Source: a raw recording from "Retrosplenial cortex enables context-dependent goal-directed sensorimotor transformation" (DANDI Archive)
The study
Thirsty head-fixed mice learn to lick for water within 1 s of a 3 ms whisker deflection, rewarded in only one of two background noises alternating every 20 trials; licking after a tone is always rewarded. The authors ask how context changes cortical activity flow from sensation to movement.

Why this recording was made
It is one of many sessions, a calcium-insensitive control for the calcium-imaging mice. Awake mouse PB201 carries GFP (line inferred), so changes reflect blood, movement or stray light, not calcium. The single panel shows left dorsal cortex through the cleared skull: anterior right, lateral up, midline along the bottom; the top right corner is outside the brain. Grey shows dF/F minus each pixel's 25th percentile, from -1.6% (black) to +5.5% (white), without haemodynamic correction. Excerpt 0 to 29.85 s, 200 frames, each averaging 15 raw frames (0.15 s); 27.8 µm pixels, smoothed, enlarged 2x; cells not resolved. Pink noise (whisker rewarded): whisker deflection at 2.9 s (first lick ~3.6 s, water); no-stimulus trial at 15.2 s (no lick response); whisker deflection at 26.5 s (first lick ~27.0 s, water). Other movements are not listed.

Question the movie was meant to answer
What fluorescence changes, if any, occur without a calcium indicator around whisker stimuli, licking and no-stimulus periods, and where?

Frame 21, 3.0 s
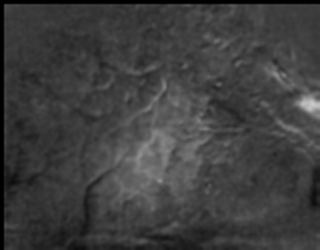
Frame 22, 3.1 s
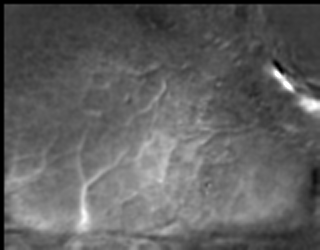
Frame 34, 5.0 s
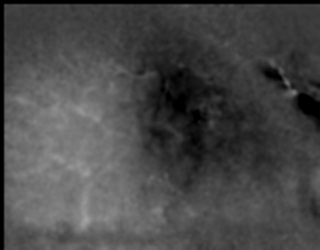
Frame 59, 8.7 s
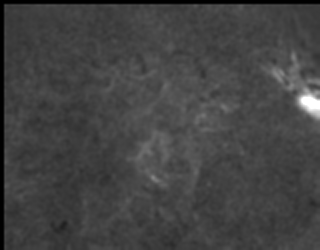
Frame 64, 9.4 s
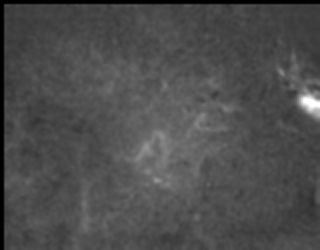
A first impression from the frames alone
A vein behaves like a sawtooth: slow darkening over seconds, then a flip to bright in about 0.15 s, strongest at the midline end. Frames: the vessel is dark at 1.7 to 3.0 s and bright at 3.1 s. It is bright again at 9.8 s, fades through 15.3 s, is dark at 17.9 s and flips again between 22.2 and 22.4 s. The change is greatest where the vessel meets the midline and weaker along its branches. It is still bright at 26.4 s, about 4 s after the previous event, so its starting state depends on time since the last one. It darkens while the central arterial territory stays bright, so its filling does not simply follow arterial inflow. Inference: a compliant vein entering the sagittal sinus is squeezed or emptied by brain movement and refills passively. An axial focus shift could mimic the fast step but less easily the slow recovery.

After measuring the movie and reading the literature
Midline brain vein brightens as movement begins
In mice performing a licking task, a large vein near the brain's midline brightens within about 0.15 to 0.3 seconds around the start of licking bouts, probably because it loses blood, a vein response already published for running mice; the proposed slow refilling is not established.

What is not shown comes first. No test of vein diameter, brain height, pressure or body movement is possible here, so compression of the vein is inference. The slow half of the claimed sawtooth came out largely against the reading.

What is seen: a branching vessel entering the midline brightens by about 2 to 3% dF/F over its flanks within one or two 0.15 s frames at 3.15, 9.6, 22.35 and 26.7 s. A matched sham box stays flat. Two steps follow a whisker deflection and precede the first lick; two match no listed stimulus. Across five recordings from four mice, 11 of 11 lick trials show a rise of 1.75 to 3.31, and 6 of 7 no-lick trials show at most 0.41. One whisker trial without licking does show it, so licking itself is not required. A sixth recording, RD054, cannot be decided because its sham box rises as much.

The trunk exceeds the branches in all four main steps, but the very end exceeds the trunk in only two.

Loss of absorbing blood explains the step best. The onset profile is one even lobe without dark flanks, and the vein rises before sideways displacement peaks, though display clipping limits that timing. Against this, all medial cortex brightens in the same frame, and the vein dips when image relief is low. A change in height or focus could contribute.

The slow recovery is one interval, about 11 to 19 s, with a fitted constant of 3.9 to 5.8 s depending on the model. Four other finite fits give 1.1 to 2.2 s, two from the same mouse. In still frames, image displacement accounts for 70% of vein variance, and the central territory keeps brightening as the vein darkens (r = -0.73 at 12-22 s). Refilling, slow repositioning and vascular tone cannot be separated. Dependence on elapsed time rests on three intervals.

Averaging 15 raw frames limits timing to 0.15 s, and percentile subtraction makes 'dark' relative to this clip. Neither creates a vessel-specific step. Excerpting limits the recovery claim most.

The passages and captions read in the source paper do not mention it. The nearest paper opened, PMC11931294, reports the same kind of event: draining veins beside the sagittal sinus lose haemoglobin early at locomotion onset. PMC4181491 reports dural constriction during locomotion, and PMC12119086 vascular contamination of GFP signals. What is left as new is its appearance around licking trials in these control recordings, a useful caution for signals beside the midline. The refilling rule remains open.

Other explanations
1. Lateral image shift. Against for the step: even profile and vein leading displacement. For: dips at low relief, 70% shared variance in still frames, 1 raw-pixel peak shift. About 5% as main cause of the step; about 10% for the tail, though it shapes the later waveform.
2. Axial movement, focus or change in tissue thickness at the midline. For: diffuse medial brightening in the same frame; tail relaxes with displacement. Against: no negative flanks, though a broad brightening could mask them. About 20% for the step, about 30% for the tail.
3. Tail as delayed venous volume or slow vascular tone linked to the arterial territory. For: r = -0.73 between vein and central territory at 12-22 s; against: only -0.28 at 15-22 s, and the dip of the territory is earlier. About 20% for the tail.
4. Active constriction. No evidence either way; a version of the venous account, about 10% within it.
5. Calcium. Excluded as sole cause if the inferred GFP line is right.
6. Display and averaging. 15-frame averaging hides timing finer than 0.15 s; percentile subtraction makes 'dark' relative to this clip; clipping flattens peaks. None makes a step that a sham box lacks.

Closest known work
Nearest: PMC11931294 (Eyre et al. 2025; opened). Large draining veins by the sagittal sinus show a fast early fall in total haemoglobin at locomotion onset, ahead of the local rise, unrelated in size to the locomotion event (2343 events, 40 mice). Same: vessel type, direction, fast onset. Differs: haemoglobin spectroscopy and running, not GFP and licking. Left as new: its occurrence around licking trials in GFP and GCaMP widefield control data, and an unproven slow recovery. It cites Zhang et al. for sharp constrictions of these veins and Gao & Drew 2016 for dural constriction with pressure rise (not opened).
PMC4181491 (Gao & Drew abstract; opened): most dural vessels constrict during locomotion (-11.2%), pial veins dilate slowly. Differs: single-vessel diameters.
PMC12119086 (passages opened): GFP fluorescence changes at locomotion through haemodynamic occlusion, sometimes vessel-shaped. Differs: no draining-vein step seen in the passages read.

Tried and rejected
My earlier count of 5 of 5 movies: withdrawn, RD054 fails the sham test. Earlier claim that the central territory recovers by 13.5 s: withdrawn, it keeps rising. Step strongest at the very end: only 2 of 4. Lateral shift as full cause of the step: disfavoured. Single sawtooth: rejected. Common recovery constant of 4-6 s: not reproduced; two fits gave no finite tau. Licking as the necessary trigger: rise precedes recorded first lick in both main whisker trials, and one no-lick trial has it. Literature searches for abdominal or brain-motion coupling found nothing usable.

